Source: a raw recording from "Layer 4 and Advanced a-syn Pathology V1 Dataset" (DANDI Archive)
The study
Alpha-synuclein preformed fibrils, which seed Lewy-like aggregates, were injected into mouse primary visual cortex (V1), and neuronal calcium was imaged there in vivo: in layer 4 at 3-6 months after injection (Scnn1a-Cre:GCaMP8s mice) and at an advanced stage in Thy1-jRGECO1a mice.

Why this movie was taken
It is one of many runs collected to follow V1 activity; it was not chosen for what it shows. It is a spontaneous activity run in a live Scnn1a-Cre:GCaMP8s mouse, 3 months after injection; the file does not say whether the mouse got fibrils or was a control. Two-photon imaging of GCaMP8s, mainly in layer 4 excitatory neurons; it brightens when they fire and does not label aggregates. Left: fluorescence, fixed contrast. Right: same field, dF/F above each pixel's 30th percentile in this clip, black 0% to white +126%; decreases below baseline are not shown, fine speckle is noise and embossed edges are motion. Imaged at 10 Hz, 4 raw frames averaged per movie frame (0.4 s), 0-59.6 s, an excerpt (raw frames 563-1162 of 3000). Rigidly aligned (largest shift 7 px), smoothed, downsized; bleaching not corrected. Scale not recorded; orientation may be rotated or mirrored.

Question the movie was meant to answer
Without a designated visual stimulus, which cells in this field change in calcium signal, when, and how are any changes distributed in space and time?

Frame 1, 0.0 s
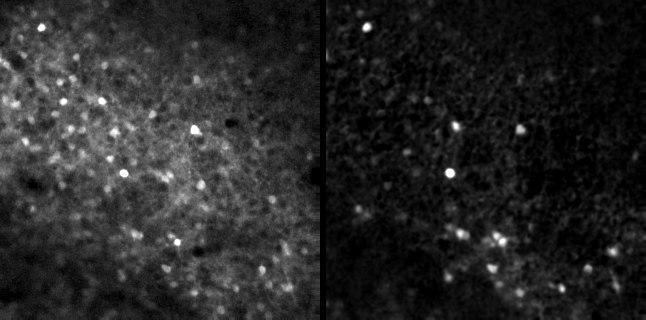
The tissue is mouse V1 in a living animal, where Scnn1a-Cre restricts GCaMP8s mainly to layer 4 excitatory neurons. These cells receive visual input from the thalamus and recurrent input from each other, and relay it largely to layer 2/3. When one fires, calcium enters through voltage-gated channels and the sensor brightens, then dims as calcium is cleared. With no designated stimulus, firing reflects ongoing thalamic and cortical drive, shaped by arousal and whatever the animal sees. The wider study asks whether seeded alpha-synuclein pathology alters this activity, but this mouse's treatment is unknown and aggregates are unlabelled.

Labelled somata and hazy neuropil form a diagonal band, probably where the plane cuts layer 4 obliquely or where expression is densest. Dark gaps within it are probably blood vessels.

The network is sparsely active now. Around fifteen somata stand above baseline, several clustered in the lower part of the band, including adjacent pairs, while most labelled neurons and the neuropil stay near baseline. Some bright somata toward the upper left barely register in dF/F, so their brightness reflects strong expression or steadily high calcium rather than a current transient. The active cells may have begun firing before this excerpt, so their onsets are unknown.

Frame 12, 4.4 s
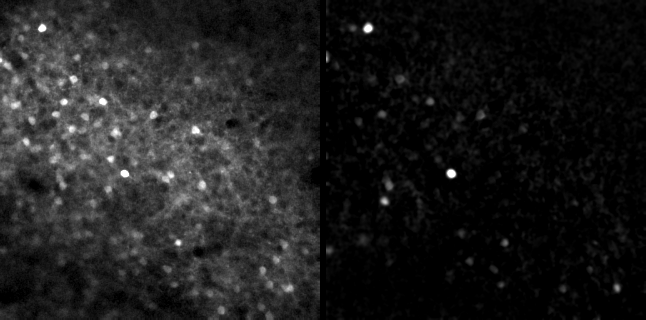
The shared activity in the lower part of the band is subsiding while other neurons take over, so the active group is changing rather than the whole network switching on or off. The lower somata together lose about 40% of their GCaMP8s signal within 0.8 s, then fade more slowly to a small remainder by 4.4 s. In other work GCaMP8s clears a brief response with a half-decay well under a second [PMC10060165], so the slow tail probably reflects continued or repeated firing as well as calcium clearance. Two of these cells brighten again near 2.0–2.4 s while the others stay low, so common input may have ended for most of the group, but the decline is not fully joint. Their onsets were missed.

Higher in the band, two neighbouring neurons rise clearly, peak near 2.8 s at roughly 75–110% above baseline and fade. By 4.4 s another close pair, left of the central active cell, has begun to brighten. The central neuron and one near the upper left edge stay strongly raised, probably through repeated firing. Each is above its own clip baseline, so strong expression alone cannot explain it. Neuropil shows no lasting rise, arguing against a sustained field-wide event.

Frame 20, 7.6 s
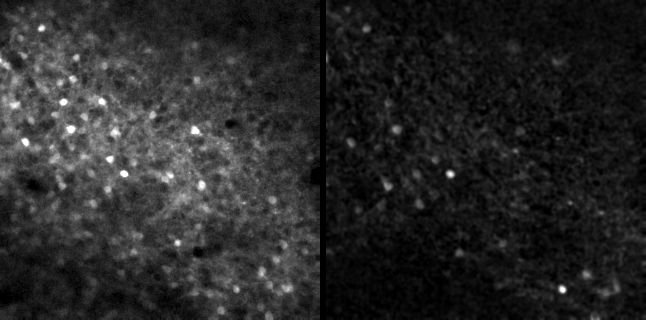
Activity is now carried by single neurons on separate schedules rather than by a shared group. Near the lower end of the band, one neuron of the earlier lower group, down to about 40% above baseline at 4.8 s, climbs past the top of the dF/F scale by 5.6 s, stays there through 7.2 s and starts to dim by 7.6 s. A plateau this long probably reflects a burst or repeated spikes, since one brief response should have decayed. Cells around it do not jump with it, so its drive is probably cell-specific, whether selective synaptic input or its own excitability.

The close pair left of the central neuron also separates: one cell fades while the other peaks near 5.6 s, so proximity did not impose synchrony. The central and upper-left neurons dim gradually, suggesting tapering firing. From about 6 s, two neurons farther left in the band rise modestly and persist. A faint neuropil haze there around 6 s is too close to motion and noise to call a population event.

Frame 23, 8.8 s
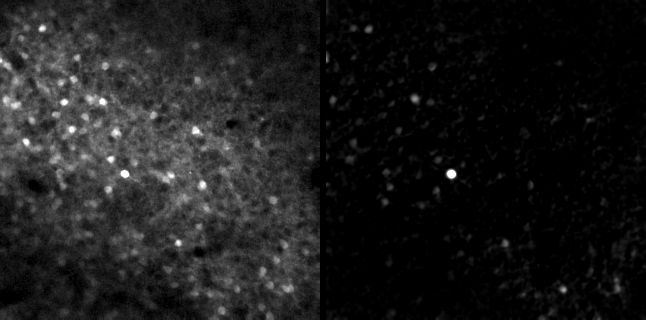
The central neuron is firing more strongly again while most of the network quiets, so its earlier dimming was a lull rather than the end of its activity. Its GCaMP8s signal, still high at 8.0 s, is back at or above the top of the dF/F scale by 8.4–8.8 s. Calcium is therefore entering faster than it is cleared, probably through renewed or higher-frequency spiking. Its neighbours do not rise with it, again pointing to selective input or its own excitability.

The neuron near the lower end of the band drops sharply to about 80% above baseline by 8.0 s and is still near 65% at 8.8 s, consistent with its burst ending and firing tapering. Higher in the band, one of the two neighbours that rose early in the clip brightens again at 8.0 s, peaks near 8.4 s and remains raised; the cell beside it rises only briefly and fades.

By 8.8 s the diffuse neuropil signal has also sunk. That may reflect less summed activity in axons and dendrites, but motion around 8.0 s means a slight focal shift could contribute.

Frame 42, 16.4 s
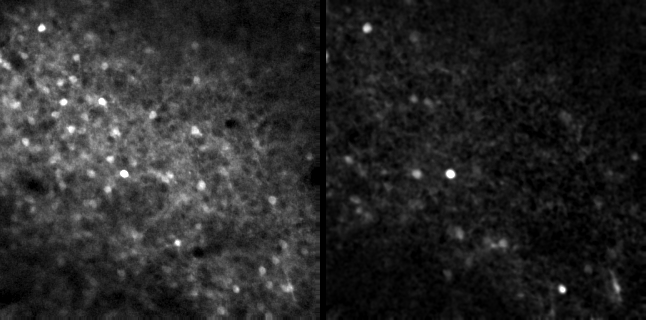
The network drops into a brief, deep quiet spell near 9.2 s, pauses again more mildly near 12.8 s, and then moves into a renewed but still sparse round of firing, while the central neuron stays at or above the top of the dF/F scale in every frame. Such long elevation probably reflects sustained or repeated spiking, though unusually slow calcium clearance in this cell remains possible. A neuron higher in the band, raised since 8.4 s, also keeps a strong signal through most of this spell.

By 14.0 s the upper-left neuron brightens again and several neurons left of the central cell rise. The higher neuron fades by 15.2 s as its neighbour peaks, so this close pair overlaps without matching. One cell left of the central neuron has dimmed by 16.4 s while another, closer to it, has brightened. Lower-band cells join from about 14–15 s, and the earlier lower-end burster is strongly raised from 15.6 s.

The loosely clustered onsets suggest a modest rise in shared drive or arousal, with each cell's inputs setting its timing. The faint neuropil haze fluctuates too much to confirm this, and a thin bright process near the lower end could be dendritic calcium or a focal shift.

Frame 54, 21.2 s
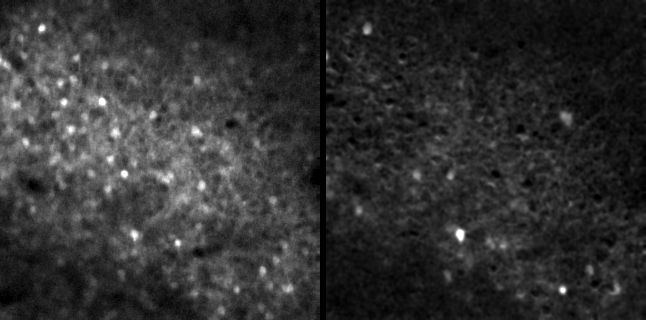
The central neuron's long active period ends while a lower-band neuron takes over as one of the strongest responders, so activity is handed between cells rather than rising everywhere. The central cell's GCaMP8s signal stays high through about 19 s, then falls in steps and is down to about half by 21.2 s. This makes a permanent failure to clear calcium less likely and favours sustained firing that tapered off. Its left neighbour holds a moderate signal and fades less, so the two are not locked together.

The lower-band neuron, modestly raised since 16.4 s, steps up at 19.2 s and again at 20.8 s, when it passes the top of the scale. Cells just beside it dip near 18 s and return weakly as it climbs, hinting at shared local input. Another neuron, far across the band, appears by 20.4 s. The lower-end burster stays strongly raised almost throughout, suggesting continued spiking.

At 21.2 s neuropil brightens by roughly a tenth across the field. The same cells stay in place but look blurred, so the brain is moving. Blur cannot add light, so increased activity in axons and dendrites, perhaps arousal-linked, is plausible, though a small depth shift could contribute.

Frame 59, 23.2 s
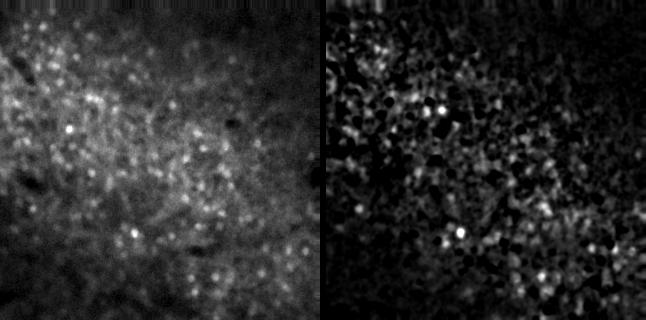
The brain appears to be shifting relative to the imaging plane, so most of this apparent surge is probably different neurons coming into focus rather than layer 4 firing together. From 22.4 s, and strongly by 22.8–23.2 s, many labelled somata fade or vanish, including bright cells that were near baseline, while others appear between them. The probable vessel at the upper left also changes profile. Firing cannot rearrange cells and a vessel this way. Against a baseline from the earlier plane, newly exposed cells read as raised and the lost ones as dark holes.

The lower-band neuron stays near the top of the scale throughout, so its continued firing is plausible, though a new depth through its soma could alter its signal. The lower-end burster dims from 22.0 s and is lost by 22.8 s, which cannot be read as its burst ending. The pair brightening higher in the band is equally ambiguous.

Body movement is a likely cause, and could also raise arousal and V1 firing, but these frames cannot separate that from displacement.

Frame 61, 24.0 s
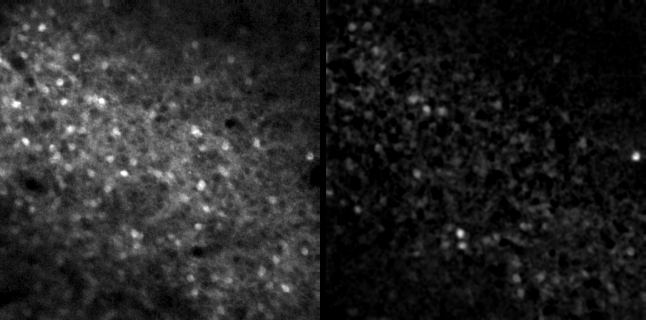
The brain is settling back toward its earlier imaging plane, and the layer 4 network underneath proves sparsely active. By 24.0 s many of the familiar bright somata have returned and most raised spots and dark holes have faded together. This supports the view that the apparent surge was mainly displacement, although a brief arousal-linked response hidden within it cannot be excluded.

The few cells still raised are better candidates for firing. The lower-band neuron stays near the scale maximum through 23.6 s and then dims, while the cell touching it becomes distinct; residual focal change could contribute to both. Beside the probable vessel at the far side of the field, a neuron becomes strongly raised between 23.6 and 24.0 s, probably a fresh spike burst, since its surroundings are settling rather than brightening. The pair higher in the band fades with the displacement. No strong signal returns near the lower end, so the earlier burster probably quieted while out of focus.

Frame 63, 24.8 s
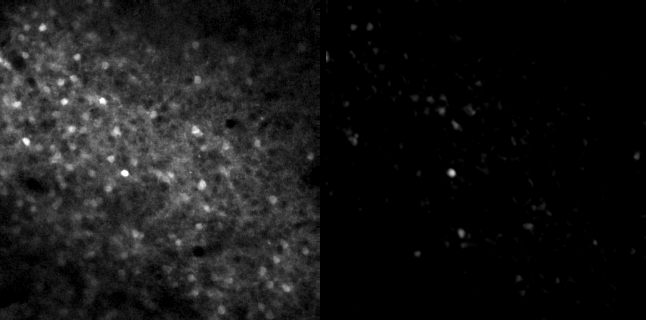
The layer 4 network falls quiet as a whole while one neuron starts firing again. The central cell, probably the same one whose long active period tapered off around 21 s, is near baseline at 24.0 s, raised by 24.4 s and strongly raised by 24.8 s. It brightens while its surroundings dim and the familiar cells stay in place, so renewed spiking explains it better than displacement. Its left neighbour fades, again arguing against shared drive between them.

The far-side neuron loses most of its signal within 0.8 s, fitting a brief burst followed by calcium clearance. The lower-band neuron declines more gradually and the cell touching it nearly disappears, probably as firing tapers. A weak new signal in a cell to their left may be modest firing.

Neuropil also darkens, and its dF/F falls to or below baseline almost everywhere. Less summed activity in axons and dendrites is likely, possibly after an arousal-linked rise during the movement, but residual focal change could contribute.

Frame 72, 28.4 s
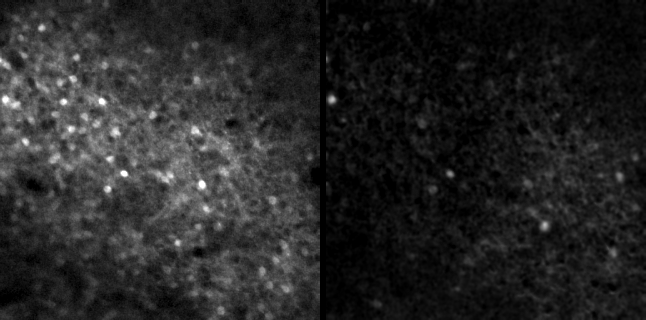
The layer 4 network reaches a deep lull and then becomes active again, first in scattered cells and then in the neuropil. From 25.6 to 26.4 s, almost everything sits at or below baseline. The central neuron stays moderately raised, so it probably keeps firing through the lull, and it strengthens again by 27.2 s before dimming.

By 27.2 s, a weak haze returns and a close pair higher in the band rises modestly. A neuron at the band's left edge is strongly raised by 28.0 s and stays so. A bright cell right of the central neuron rises by 28.0 s and sinks by 28.4 s, as a different neuron below it becomes strongly raised, suggesting brief, separate bursts.

By 28.4 s, diffuse neuropil signal has spread through the lower band, gaining 10–15% there within 0.4 s but only a few percent at the opposite side. Cells and vessels keep their usual sharpness and places, so this regional rise is better explained by summed axonal and dendritic activity, perhaps from thalamic, recurrent or arousal-linked drive, than by a focal shift.

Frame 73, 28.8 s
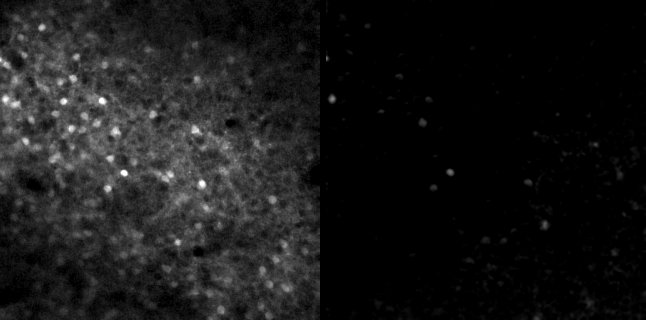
The diffuse activity that had spread through the lower band by 28.4 s collapses within 0.4 s, so this was a brief fluctuation rather than the start of a sustained network-wide event. Neuropil dF/F falls to or below baseline across nearly the whole field, leaving only weak patches in the lower band. GCaMP8s is fast enough for a sudden drop in summed axonal and dendritic activity to contribute. Somata and vessels keep the same places and sharpness across the drop, so refocusing does not explain it. Quiet somata and even vessel interiors dim too, however, so a field-wide brightness change probably adds to it.

The raised somata stay in place but dim together. The central neuron and a cell just below and to its left remain raised, as does the left-edge neuron, probably through tapering firing and lingering calcium. The recently active cell below and right of the central neuron loses much of its signal, and the one near the far side nearly disappears, fitting short bursts ending. Such joint dimming includes the field-wide change, so it does not prove shared silencing.

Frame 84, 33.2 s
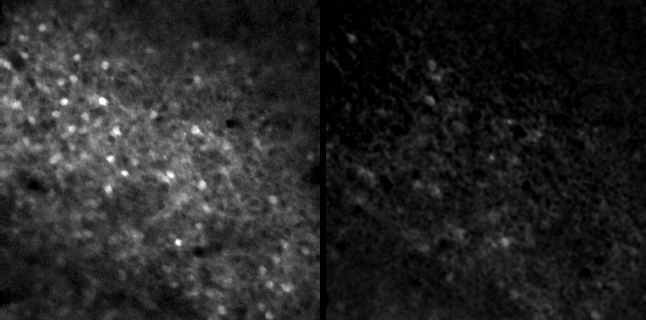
The layer 4 network sinks into another lull, the lowest so far, then begins a weak, scattered recovery before the brain moves again. The central neuron's GCaMP8s signal falls stepwise from 28.8 s to near baseline by 31.6 s, while the left-edge neuron also fades. Near 30.0 s light has dropped by about a quarter or more across the whole field, including quiet somata and vessel interiors, so a field-wide brightness change probably adds to reduced neuropil activity. With somata holding their places and sharpness, displacement does not explain it.

A small group at the lower end of the band rises from about 31.2 s. By 32.4 s, a cell just below and left of the central neuron, one just above and left of it and a close pair farther up are modestly raised. The central neuron stays quiet, so these cells again follow separate schedules, perhaps under slightly rising shared drive.

At 33.2 s, diffuse signal spreads across the field with embossing, and many somata blur. Movement distorts single-cell readings, so neither the newly raised neuron beside the lower vessel nor the lost lower-end signals can be read confidently. The field also brightens overall, so arousal-linked neuropil activity may be part of it.

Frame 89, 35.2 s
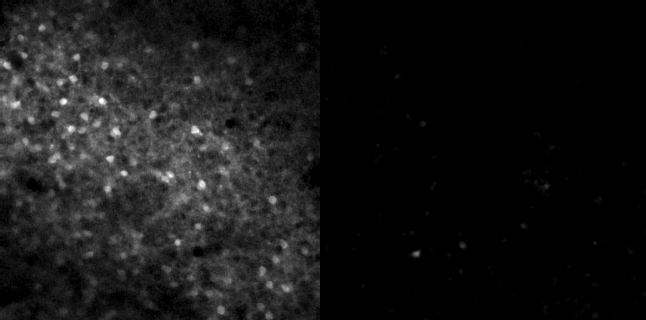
The field-wide haze proves temporary, and a few lower-band neurons remain as better candidates for firing. By 34.0 s the familiar somata are mostly compact again, yet weak diffuse signal persists through 34.8 s. Some real activity in axons and dendrites, perhaps arousal-linked, may therefore accompany the movement, though embossing shows that residual displacement contributes.

The raised neuron beside the lower vessel loses its signal by 33.6 s, whereas the cell just above that vessel peaks at 34.0 s and fades, fitting either a brief burst or passing refocus. Farther left, two neurons become distinct at 34.0 s. The leftmost strengthens by 34.4 s and is still raised at 35.2 s, while the other dims sooner. Their persistence as the tissue settles favours spiking on separate schedules.

At 35.2 s, dF/F falls to or below baseline almost everywhere within 0.4 s. Neuropil activity may have dropped, but so abrupt and uniform a fall, including quiet somata and vessel interiors, also suggests a field-wide brightness change. Cells stay as sharp as before, which argues against a focal shift.

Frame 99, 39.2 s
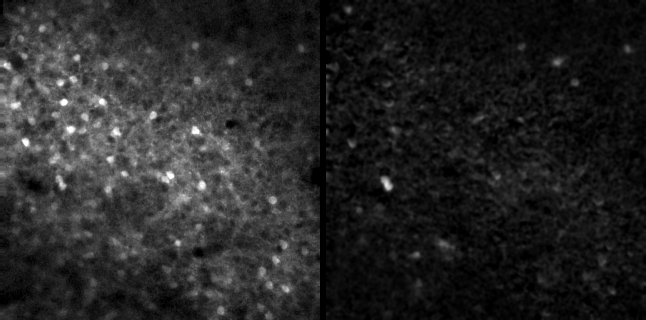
The layer 4 network passes through another deep lull, with almost no cell above baseline at 36.0–36.4 s, and then returns in a pattern mixed with tissue movement. The leftmost of the lower neurons, still raised at 35.2 s, is weak by 36.0 s, as its firing probably ends.

By 37.2 s, two touching neurons near the left-hand vessel are strongly raised, and they stay so through 39.2 s. Sustained spiking, perhaps from shared input, is plausible. However, embossed texture appears with them and some familiar somata later dim, so a new depth through this pair could also explain a step that holds.

From about 38.0 s, several neurons in the sparsely labelled region above the band rise modestly and persist, and a cell at the band's left edge brightens by 38.4 s. Diffuse signal grows gradually too, consistent with returning axonal and dendritic activity, but it extends into weakly labelled tissue while the lower vessel loses definition. Displacement probably contributes, so a population-wide reactivation is not established.

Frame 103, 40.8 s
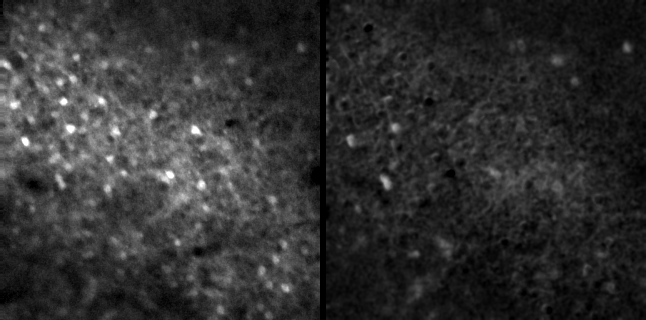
Two neurons at the left side of the band probably increase their firing before the brain moves again. Their GCaMP8s signals build from 39.2 s, are clear by 40.0 s and persist through 40.8 s, while most familiar somata around them show no matching rise. Their overlapping timing allows shared input but does not establish it. A cell farther along the band also looks raised near 40.0 s, but its elongated, embossed outline makes displacement a strong alternative.

The touching pair near the left-hand vessel stays raised as motion texture changes around it, which modestly favours sustained spiking, and fades from about 40.0 s, when tapering firing and blur cannot be separated.

At 40.8 s, familiar somata blur but remain in place while light rises across the field, by about 7% in 0.4 s. Movement within the frame can blur small bright somata and leave dark spots, but it cannot add light. Increased activity in axons and dendrites, perhaps linked to movement and arousal, is therefore a plausible part of this haze, which is strongest in the middle-to-lower band. A small depth shift remains possible.

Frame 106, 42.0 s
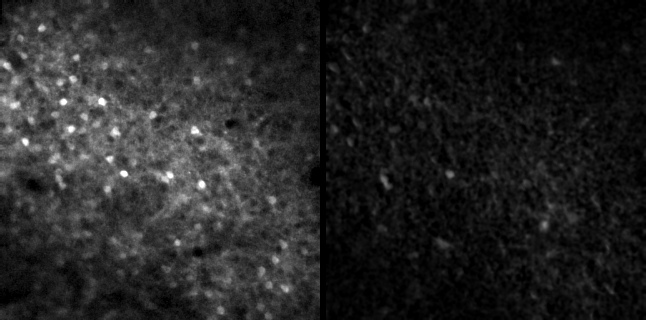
The brain steadies, and the layer 4 network is again mostly quiet. The diffuse signal persists at 41.2 s, gives way to strong embossing by 41.6 s, especially in the upper left of the band, and falls back by 42.0 s as vessel edges and somata sharpen. The end of movement explains the sharpening. Because the whole field also loses about a tenth of its light, activity in axons and dendrites has probably fallen too, although a small depth change could contribute.

The two left-side neurons fade towards baseline by 42.0 s, consistent with tapering firing and calcium clearance. The touching pair near the left-hand vessel dims but remains raised even as the tissue settles, which supports at least some real, sustained activity.

The central neuron, quiet since about 31 s, reads as a dark hole through 41.6 s, then is about 50% above baseline by 42.0 s. Steadying could restore its baseline; the excess suggests fresh spiking, or a plane passing closer to its centre. A similar new signal above the lower vessel, in the cell that burst near 28.4 s, builds from 41.2 s and outlasts the movement, making real firing plausible there.

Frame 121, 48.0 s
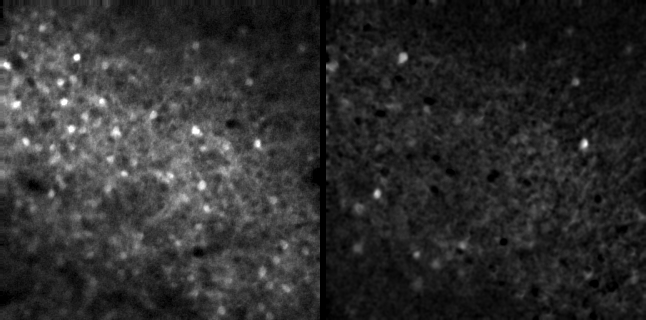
The layer 4 network moves through another neuropil lull, milder than the earlier ones, into a slow, scattered recruitment of single neurons, before movement obscures it at 48.0 s. By 43.2 s the central neuron has lost its brief excess, fitting one short burst followed by clearance, and diffuse dF/F is near or below baseline across most of the field, apart from embossed texture at the upper left. Two neurons, one below the band and one near the upper left edge, are clearly raised by 44.0 s. Another below the band and one on the far side join by 44.8 s. A cell just below the fading touching pair is strong by 46.0 s, and a left-edge cell and a mid-band cell peak near 47.2 s.

Staggered onsets and signals lasting seconds suggest sustained spiking driven by each cell's own inputs. However, slow focal drift could expose some of these cells, especially in weakly labelled tissue.

At 48.0 s, haze spreads while familiar somata blur but stay in place. Because light also rises field-wide, real neuropil activity may accompany the movement. The far-side neuron doubles its signal in this frame; blur alone would dilute it, so firing is likely, though a depth change could contribute.

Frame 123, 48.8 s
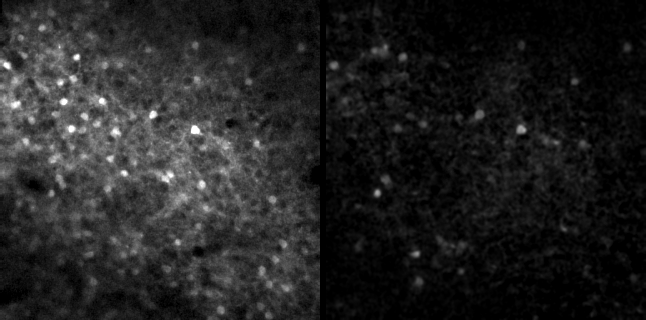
The brain steadies, and a neuron near the vessel at the band's upper edge probably resumes firing as the layer 4 network around it quiets. This is not the central neuron, which stays near baseline, but a cell that was strongly raised at the start of the clip and had faded by 3.6 s. Dark spots refill by 48.4 s as familiar somata sharpen, and the diffuse signal thins by 48.8 s. The end of movement explains the sharpening, while the loss of light suggests that axonal and dendritic activity also fell.

The upper-edge neuron is weakly raised at 48.0 s, stronger at 48.4 s and clearly raised by 48.8 s. Its gain continues after most of the blur has gone, which favours spiking. A neuron to its upper left also rises at 48.4 s, so shared input is possible, though both could still be gaining focus.

The far-side neuron loses most of its excess by 48.4 s, fitting a brief burst, although movement may have inflated its peak. The cell below the former touching pair and two below the band stay raised through the shift, supporting sustained firing there.

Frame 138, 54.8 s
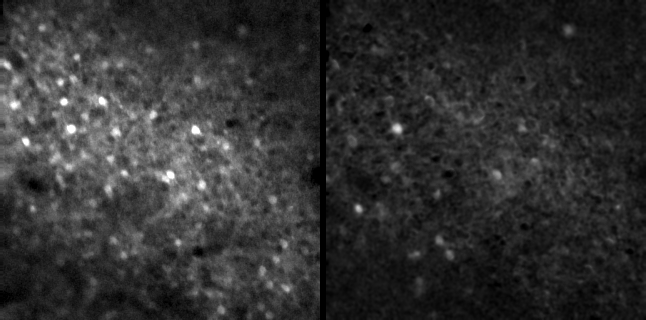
Strong firing passes from the upper-edge neuron to another cell in the left part of the band, before the brain moves again. The upper-edge neuron peaks near 49.6 s, dips by 50.8 s, recovers at 52.0 s and then fades unevenly, probably in at least two bouts of spiking, while the central neuron stays silent throughout. The neuron to its upper left has already lost its signal by 49.6 s, weakening the case for shared input.

The left-band neuron, weakly raised at 49.6 s, is clearly raised by 52.0 s and at the scale maximum from 52.4 to 53.6 s. A thin process rises from its soma toward the cell above, probably a proximal dendrite loaded with calcium by backpropagating spikes. Two cells nearer the lower left also become strong by 52.8 s; the leftmost persists.

At 54.8 s, somata blur into rims and dark spots and haze spreads, so the brain is moving, but the same cells stay in place and the whole field gains over a tenth in light. Real neuropil activity may therefore accompany the movement. A blurred cell appears in weakly labelled tissue. The left-band neuron stays bright through it, supporting continued firing, though its dimming is ambiguous.

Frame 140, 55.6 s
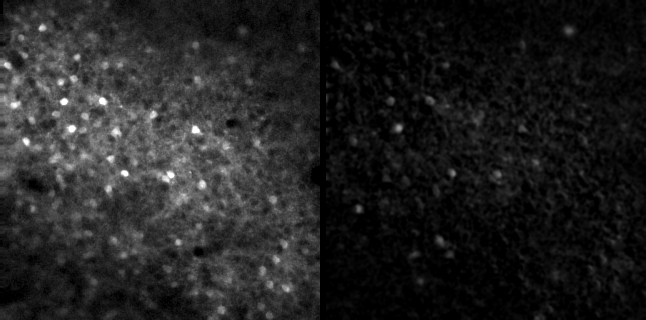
The brain steadies and diffuse layer 4 signal falls back, leaving a small set of neurons that are probably still firing. The haze thins through 55.2 s and is largely gone by 55.6 s as somata sharpen. The end of movement explains the sharpening, and the field-wide loss of light suggests that axonal and dendritic activity also fell.

The left-band neuron dims but stays clearly raised, as does the leftmost cell nearer the lower left. Their gradual decline fits tapering firing and calcium clearance. The blurred cell in weakly labelled tissue also outlasts the movement, making real activity there more plausible.

The central neuron, silent since its brief response near 42 s, goes from a dark spot at 54.8 s to faintly raised at 55.2 s and clearly raised by 55.6 s. Steadying would restore its baseline; the excess suggests new spiking, or a plane closer to its centre. Two bright upper-left somata fill in from rims to modestly raised discs, so the end of blur remains a strong explanation there.

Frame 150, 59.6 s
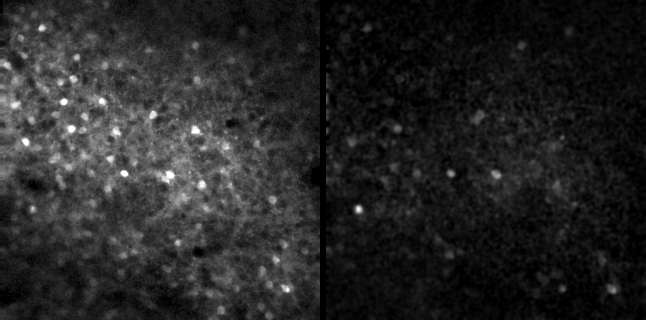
The layer 4 network sinks into one more lull, then rebuilds through a few independent neurons, with weak diffuse activity returning last. By 56.8 s, dF/F is near or below baseline almost everywhere and even the raised somata dim together. Somata stay sharp, so a field-wide brightness change, rather than a focal one, probably adds to reduced neuropil activity.

The leftmost cell nearer the lower left stays raised and is the strongest by 59.6 s, so its earlier dimming was a lull rather than its firing ending. The central neuron dips during the lull, then builds to about 100% above baseline near 58.0–58.4 s and dims only partly, a renewed active period after its long silence. To its right, one of two touching cells, already raised before the lull, fades and then brightens again by 59.6 s. Its partner rises only weakly, at a level that spill-over from its neighbour or the neuropil could explain.

By 59.6 s, a lower-end neuron also rises as haze spreads through the mid-to-lower band. Somata stay compact with little embossing, making real axonal and dendritic activity more plausible than in earlier surges, though the clip ends before its persistence can be tested.

